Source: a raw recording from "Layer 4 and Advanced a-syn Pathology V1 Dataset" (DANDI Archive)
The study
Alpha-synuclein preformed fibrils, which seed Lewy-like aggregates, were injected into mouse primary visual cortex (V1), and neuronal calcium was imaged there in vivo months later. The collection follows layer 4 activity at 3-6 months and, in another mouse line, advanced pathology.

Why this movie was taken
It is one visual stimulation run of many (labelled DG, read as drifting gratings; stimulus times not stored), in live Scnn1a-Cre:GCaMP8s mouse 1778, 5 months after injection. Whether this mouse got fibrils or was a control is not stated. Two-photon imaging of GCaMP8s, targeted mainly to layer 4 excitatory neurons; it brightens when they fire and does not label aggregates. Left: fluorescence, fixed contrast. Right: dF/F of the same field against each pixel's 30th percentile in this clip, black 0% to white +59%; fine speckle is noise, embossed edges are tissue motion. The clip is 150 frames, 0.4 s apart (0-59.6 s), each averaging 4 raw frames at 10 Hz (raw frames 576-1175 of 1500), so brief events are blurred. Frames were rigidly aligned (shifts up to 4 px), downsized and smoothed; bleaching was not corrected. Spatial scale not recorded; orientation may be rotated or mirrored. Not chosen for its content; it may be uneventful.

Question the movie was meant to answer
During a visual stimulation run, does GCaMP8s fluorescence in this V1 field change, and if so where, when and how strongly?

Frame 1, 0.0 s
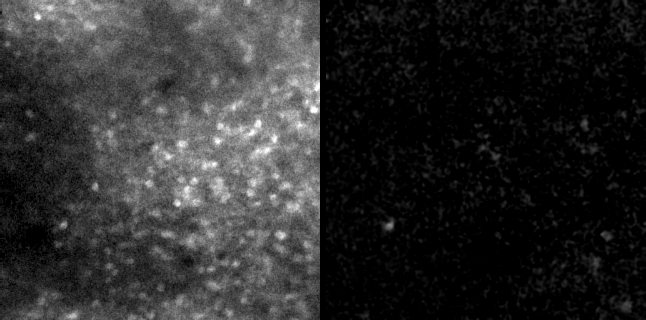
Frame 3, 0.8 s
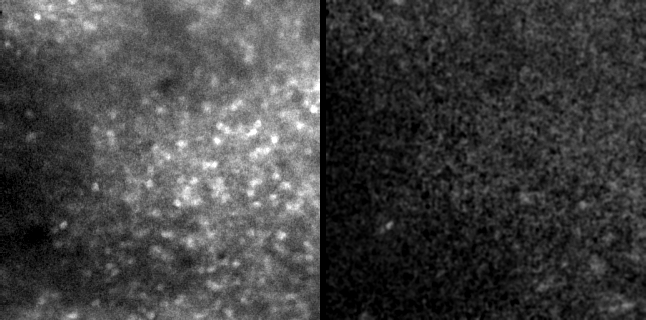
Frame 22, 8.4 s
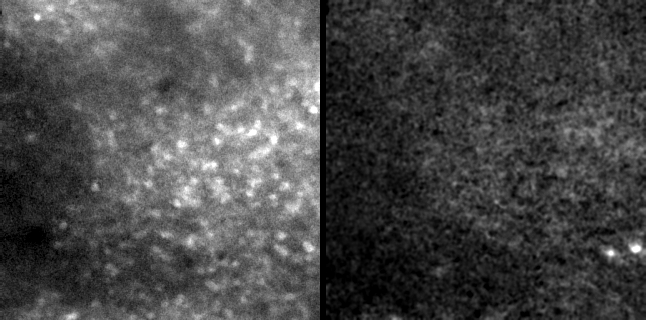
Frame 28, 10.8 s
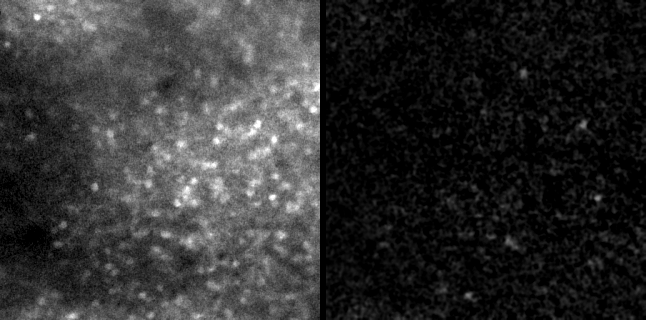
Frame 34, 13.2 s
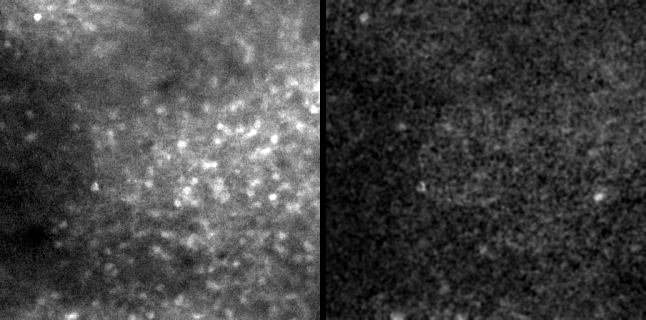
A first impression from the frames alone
A weakly active neuron shows up mainly in the lulls, out of phase with the field-wide brightening. Seen: a compact signal at one position is faintly raised at 0.0, 3.2, 10.8-11.6, 15.2, 23.6 and 47.6 s, with possible traces at 19.6 and 27.2 s. These times fall late in the 4 s cycle, when the diffuse GCaMP8s signal is falling or absent. A different soma close by is the one visible in bright frames (4.8, 18.0-18.4 s). Inference: the cell may respond to stimulus offset or the inter-stimulus screen, or may be suppressed by gratings; OFF and suppressed cells are known in V1. Rivals: calcium left over from spikes masked by the bright background; easier detection on a dark background; or a small depth cycle bringing this cell into focus in the dim phase, which would also undermine the neuropil reading of the diffuse rise.

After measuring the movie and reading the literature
One neuron fires as the field dims
In a mouse visual cortex whose overall glow rises and falls every 4 seconds, one neuron out of 228 measured most clearly lights up about a second after the glow peaks, just as it fades; this may be a reply to the end of a visual stimulus, but the stimulus times needed to test that were not stored.

The test that would settle the meaning of this signal, alignment to stimulus onset and offset, cannot be run: the times were not stored. What can be settled is whether the signal is there.

It is. The field brightens and dims every 4 s. The target, a round soma at x=257, y=124, lies 8 px from another soma that is bright with the field. With its surround removed, the target is flat through the bright part of the cycle and peaks at 3.2 s, as the field falls. It is above its own bright-phase level at 3.2 s in 15 of 15 cycles, and a cycle-rotation test gives 0.003 after correction for 228 somata. Its 4 s amplitude ranks second.

The unsubtracted signal is weaker. At 3.2 s it is raised in 11 of 15 cycles, 6 of 6 to 24 s but 5 of 9 later. Over the wider 2.8-3.6 s window it is raised in only 9 of 15 (p=0.20), and its Fourier lag failed my raw-lag criterion. Still, only 4 of 228 somata are positive at 3.2 s in raw brightness, and the target is the largest. Surround subtraction enlarges the effect but does not create it.

Motion explains 17% of the trace, yet removing it leaves the peak unchanged. Shift by phase, image match, soma width and neighbours argue against a depth cycle, though there is no z-stack. The display clips bright pixels, but barely clipped ones agree. Averaging four raw frames blurs timing to 0.4 s, so an onset order within that bin is unknown. The clip is 600 of 1500 raw frames, so whether the fading after 24 s lasts is unknown; excerpting could exaggerate it. Neither would create locking.

I read the signal as probably an offset response (55%), because its rise shares a 0.4 s bin with the field's fall; a late response to the grating is a serious alternative (30%). Suppression is disfavoured because the signal falls before the field rises.

The cell could not be found in the mouse's other runs, and late cells in other grating runs are too weakly defined to count as repeats. The spontaneous run has no locking beyond chance.

The nearest known result is PMC10849505, where a V1 layer 2/3 subpopulation fires about 300 ms into the grey period after gratings; OFF cells have also been imaged in V1, partly in layer 4 (PMC9072422). The observation is real, its cause is unproven, its likely kind is known, and it says nothing about alpha-synuclein.

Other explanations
1. Late ON response, or the phase of a slow drifting grating reaching this receptive field, about 30%: fits the same lag; not excluded. 2. Grating suppression with release, about 7%: the signal is a brief peak falling to 104 by 0.4 s, before the field rises at 0.8 s; a spiking floor is not measurable. 3. Surround subtraction making or enlarging the rise, about 5% for the whole effect: it does enlarge it (26 subtracted vs 14 raw at 3.2 s), but the raw 3.2 s peak exists and is the largest of 228. 4. Motion or depth cycle, under 3%: shift by phase at most 0.1 px, image match 0.914-0.919 in all phases, soma width unchanged, nearby somata change -7 to +3 against +26. Against me: correlation with y shift 0.30, and motion terms explain 17% of the trace, but after removing them the 3.2 s peak is unchanged (19.2) and 13 of 15 cycles stay positive. No z-stack exists to finish this test. 5. Leftover calcium, or easier detection on a dark background: the latter helps the eye; neither explains a raw rise at 3.2 s. 6. Clipping: 11 of 36 almost never clipped pixels show the same curve. 7. Screen light leak in the field signal: amplitude follows local brightness (r=0.92) with a small offset; the darkest vessel is clipped so gives no direct test. It would not make a soma-specific late peak.

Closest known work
PMC10849505 (opened, passages), nearest: mouse V1 layer 2/3 two-photon imaging; a subpopulation is activated about 300 ms after the grey period starts following gratings. Same: cells firing after gratings end. Differs: layer 2/3, 250 ms static gratings, known stimulus times. Left as new here: only that a similar-looking cell is seen in a layer 4-targeted line, in one cell, without stimulus times. PMC9072422 (opened, passages): ON and OFF neurons across mouse V1, about 25% of data estimated from layer 4; differs in using receptive-field mapping. PMC5519560 (opened, passages): neuropil responses to moving gratings more reliable than nearby cells; fits the field-wide rise only. PMC7092962 (opened, passages): about 90% of layer 4 cells respond to gratings; nothing on offset cells in passages read. PMC8643497 (opened, passages): fibril-seeded cortex, S1 not V1. PMC6098074 (opened, passages): nothing on offset responses in passages read.

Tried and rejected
One soma shifted by motion (two somata in the mean image); clipping; annulus size and coefficient; motion regression; focus; additive light leak; an 8-cycle repeat expected of an ordered direction series (autocorrelation 0.14 at lag 8); registration to the mouse's other runs (failed). My first statement that four other late somata fail the raw test while the target passes is withdrawn: on Fourier lag all five fail, and on the 3.2 s bin the target, (291,247), (235,281) and marginally (279,107), given as row, column, are positive. 'Seven cycles in a row to 24 s' is corrected to six.

